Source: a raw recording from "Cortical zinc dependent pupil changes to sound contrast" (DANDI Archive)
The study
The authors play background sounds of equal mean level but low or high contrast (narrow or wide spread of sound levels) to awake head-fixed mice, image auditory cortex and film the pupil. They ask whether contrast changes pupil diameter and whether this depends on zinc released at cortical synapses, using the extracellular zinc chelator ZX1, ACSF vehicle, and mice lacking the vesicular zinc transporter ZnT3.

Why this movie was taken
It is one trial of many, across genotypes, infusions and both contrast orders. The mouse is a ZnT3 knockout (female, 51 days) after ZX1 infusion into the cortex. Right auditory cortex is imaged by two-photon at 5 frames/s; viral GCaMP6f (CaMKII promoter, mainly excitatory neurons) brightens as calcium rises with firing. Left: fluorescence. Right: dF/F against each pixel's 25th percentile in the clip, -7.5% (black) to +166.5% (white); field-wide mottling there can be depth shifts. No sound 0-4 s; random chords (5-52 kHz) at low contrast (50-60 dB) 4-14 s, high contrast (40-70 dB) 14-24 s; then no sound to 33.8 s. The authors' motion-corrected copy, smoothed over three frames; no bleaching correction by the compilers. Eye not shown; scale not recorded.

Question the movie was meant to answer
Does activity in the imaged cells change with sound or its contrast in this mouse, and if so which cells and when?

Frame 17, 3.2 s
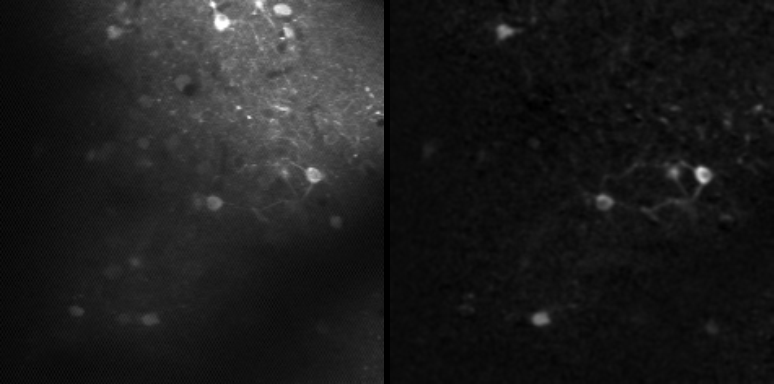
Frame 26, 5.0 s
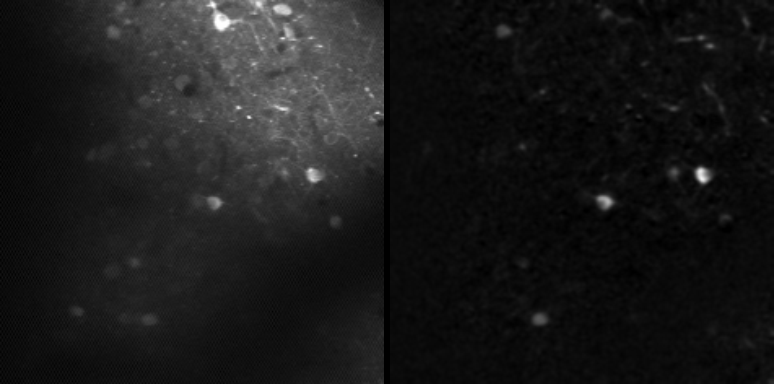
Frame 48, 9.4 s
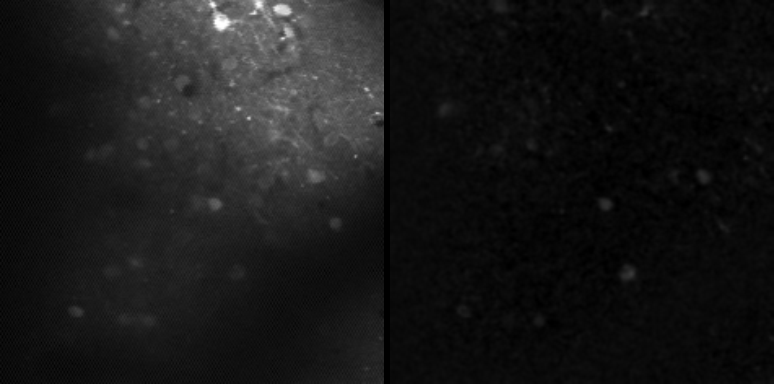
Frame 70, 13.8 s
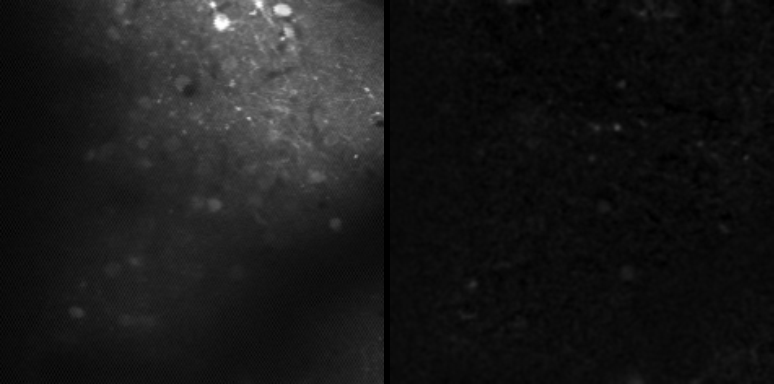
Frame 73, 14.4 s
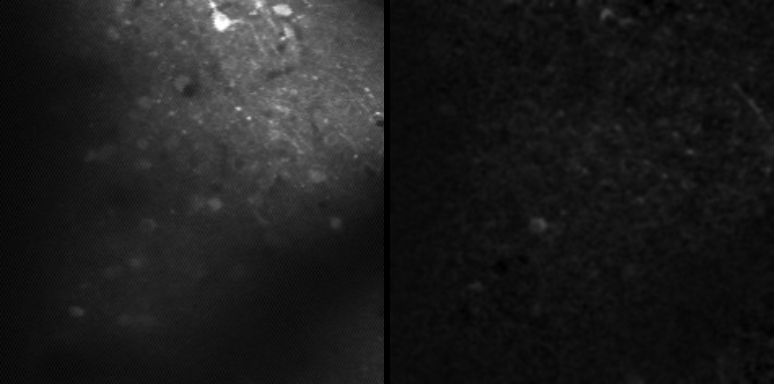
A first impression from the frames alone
Two widely separated neurons share a pattern: active before sound, run down during chords, active again in silence. Seen: the deep soma is bright at 2.8-5.0 s, fades over low contrast, is not visibly raised during high contrast, reappears faintly at 26.0-26.6 s, and is clear at 28.0-29.8 s and 33.8 s. The margin neuron fires at 3.2-3.8 s, runs down, is quiet during high contrast and fires strongly from 26.0 s. The notes propose silence preference only for the margin neuron. Known: in other work sound can suppress some cortical neurons through inhibition. Inference: a second distant cell with the same course makes a shared sound-suppressed or internally driven group more plausible, though slow bouts could coincide by chance in one trial.

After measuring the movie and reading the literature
Two distant cortical neurons active only around sound
In one trial of one mouse, two widely separated auditory-cortex neurons lit up before a 20-second sound, began no clear new activity while it played, and lit up again one to two seconds after it ended, but nothing here shows that the sound kept them quiet.

The tests that would decide this, the same cells over repeated trials and equal-length trials without sound, could not be run: every other movie is another mouse. The best available population test came out against a shared group. Counting cells that rise before and after the chords but not during them gives 1 of 36 regions here, against 1.15 expected after shifting the traces in time.

The observation itself is real. The margin neuron averages dF/F 0.40 before sound, 0.57 in low contrast, 0.00 in high contrast and 1.71 afterwards; the deep soma, about 218 displayed pixels away, averages 0.49, 0.25, -0.02 and 0.41. The pattern survives changes of region size and background subtraction, and the deep soma is plain in the crops. Drift, saturation and repeated frames are negligible; brief depth shifts cut notches only. The clip is a whole trial of one plane, so projection or averaging did not create it.

"Run down during chords" needs care. Both bouts began before sound, at about 2-2.4 s (deep) and 3 s (margin). After sound onset the traces decline almost smoothly, with time constants of 3.7 and 2.0 s, near other cells' 1.1-3.5 s. Most low-contrast signal is therefore an earlier bout's tail. Neither cell starts a new bout during the chords; deep returns at 25.2-25.4 s and margin at 25.6-25.8 s.

Does sound hold them quiet? For the pair, shifting both traces together matches this well in 1-8% of shifts, depending on assumed decay and uncorrected for picking the cells afterwards. The pair do not form a clean class: A213_203 and K113_31 join only the first bout, E215_88 and H270_237 only the second, and margin correlates better with those second two than with deep. Two network bouts that flanked the chords would suffice. Pupil does not explain it simply, being large at 14-24 s while both cells were quiet.

In untreated wild-type rec_16124267, 7 of 40 regions meet the strict rule (2.1 expected, 9 possible by shift), and one neuron is a clear example. It rises by 24.2 s, fast enough to be an offset response. The pattern needs neither knockout nor ZX1.

The source article could not be opened. The nearest paper opened, PMC9534770, already shows ongoing assemblies distinct from evoked ones in awake mouse auditory cortex; PMC2214813 shows sound-suppressed neurons. What remains is the 20 s duration, in two cells and one trial.

Judgement: observation confirmed for 2 cells; coincident ongoing bouts most likely (0.65); sound suppression possible (0.25); mechanism untested.

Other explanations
1. Sound-suppressed or silence-preferring neurons (about 0.25). For: no onset in either of the 2 cells during chords; fall from about sound onset and return 1.2-1.8 s after offset; one wild-type neuron behaves likewise (shift p 0.012-0.047, uncorrected, chosen from 40). Against: one trial; strict count at chance; margin was silent for about 3 of the 4 pre-sound seconds; the decline resembles ordinary decay.

2. Classical offset response (about 0.05). Against: the two cells start 1.2-1.8 s after offset, stay active for 8 s or more, and fired before the sound too. It fits the wild-type cell better, which rises by 24.2 s, so that cell may not be the same phenomenon.

3. Arousal or movement (about 0.03; may contribute). For: a depth shift at 1.0-1.4 s precedes the first bout. Against: shifts at 15 and 19 s have no bout, and none comes just before 25 s. Pupil is 74-76% late in low contrast but 95-116% at 14-24 s with both cells quiet.

4. Artefact of focus, drift, smoothing, scaling or excerpting (under 0.03). Control regions bright, N336_222 and P123_318 do not follow the pattern; region size and ring subtraction do not matter.

5. Zinc loss or ZX1: no evidence; a similar wild-type cell needs neither.

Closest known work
Nearest: PMC9534770 (passages opened). Two-photon imaging of awake mouse auditory cortex; ongoing assemblies differ from sound-evoked ones. Same: different cells active in silence and with sound. Differs: many repeats and population statistics; the passages read do not describe cells silent through 20 s chord streams. Left as new: only the 20 s duration and the reappearance of two cells after it, in one trial.
PMC2214813 (passages opened): awake rat auditory cortex; tones suppress background firing of some neurons, without spatial clustering. Differs: 100 ms tones, electrophysiology.
PMC8057817 (passages opened): offset responses in awake mouse auditory cortex, 30-70% of responsive neurons. Differs: short sounds; here activity also precedes sound.
PMC6230796 (passages opened): contrast gain control in mouse auditory cortex. Differs: multiunit filters, not silence against sound.
PMC5876454 (passages opened): ZX1 lowers sound-evoked responses of principal neurons. Not about silent-period bouts.
PMC12866753 (not opened; search abstract): evoked and spontaneous activity in distinct subspaces in wakefulness.
PMC10372447 (opened with search words, no match): not informative.

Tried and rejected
- Strict class count in all six movies: main 1 of 36 against 1.15 by chance; no movie above its shifted maximum. Against a shared silence-preferring group. In main, 21 of 36 regions rise during chords by this measure, which also picks up depth shifts.
- Whole-field excess of activity in silence: main p 0.06-0.15; only rec_16124283 fell below 0.05 for the mean index (0.02-0.03 at two decay constants), where activity coincides with a frame-wide shift at 24 s. Counts of strongly silent-preferring cells fell below 0.05 once each in rec_16124270 (0.01, a single cell) and rec_16124267 (0.03), at one decay constant.
- Looser class count: 3 of 36 against 0.8, maximum 5.
- Cell count under independent shifts: P 0.002-0.025 for the observed number, but it ignores synchrony and uses hand-picked cells.
- Pair shift test at 1 s decay: p 0.076, not significant.
- Depth shift as cause: rejected except for notches.
- A cell in rec_16124272 passed the formal criterion but its trace is unconvincing; a second cell in rec_16124267 passes but is weak and rises at 14 s too.
- rec_16124286 regions active at 25-29 s look too alike to be separate neurons, so were not counted.
- Projection, averaging, excerpting: the clip is one whole trial of one plane, not a projection or trial average. Three-frame smoothing blurs timing by about 0.2 s and cannot make bouts seconds long. Having one trial, with only 4 s before sound, could make chance timing look like a rule.

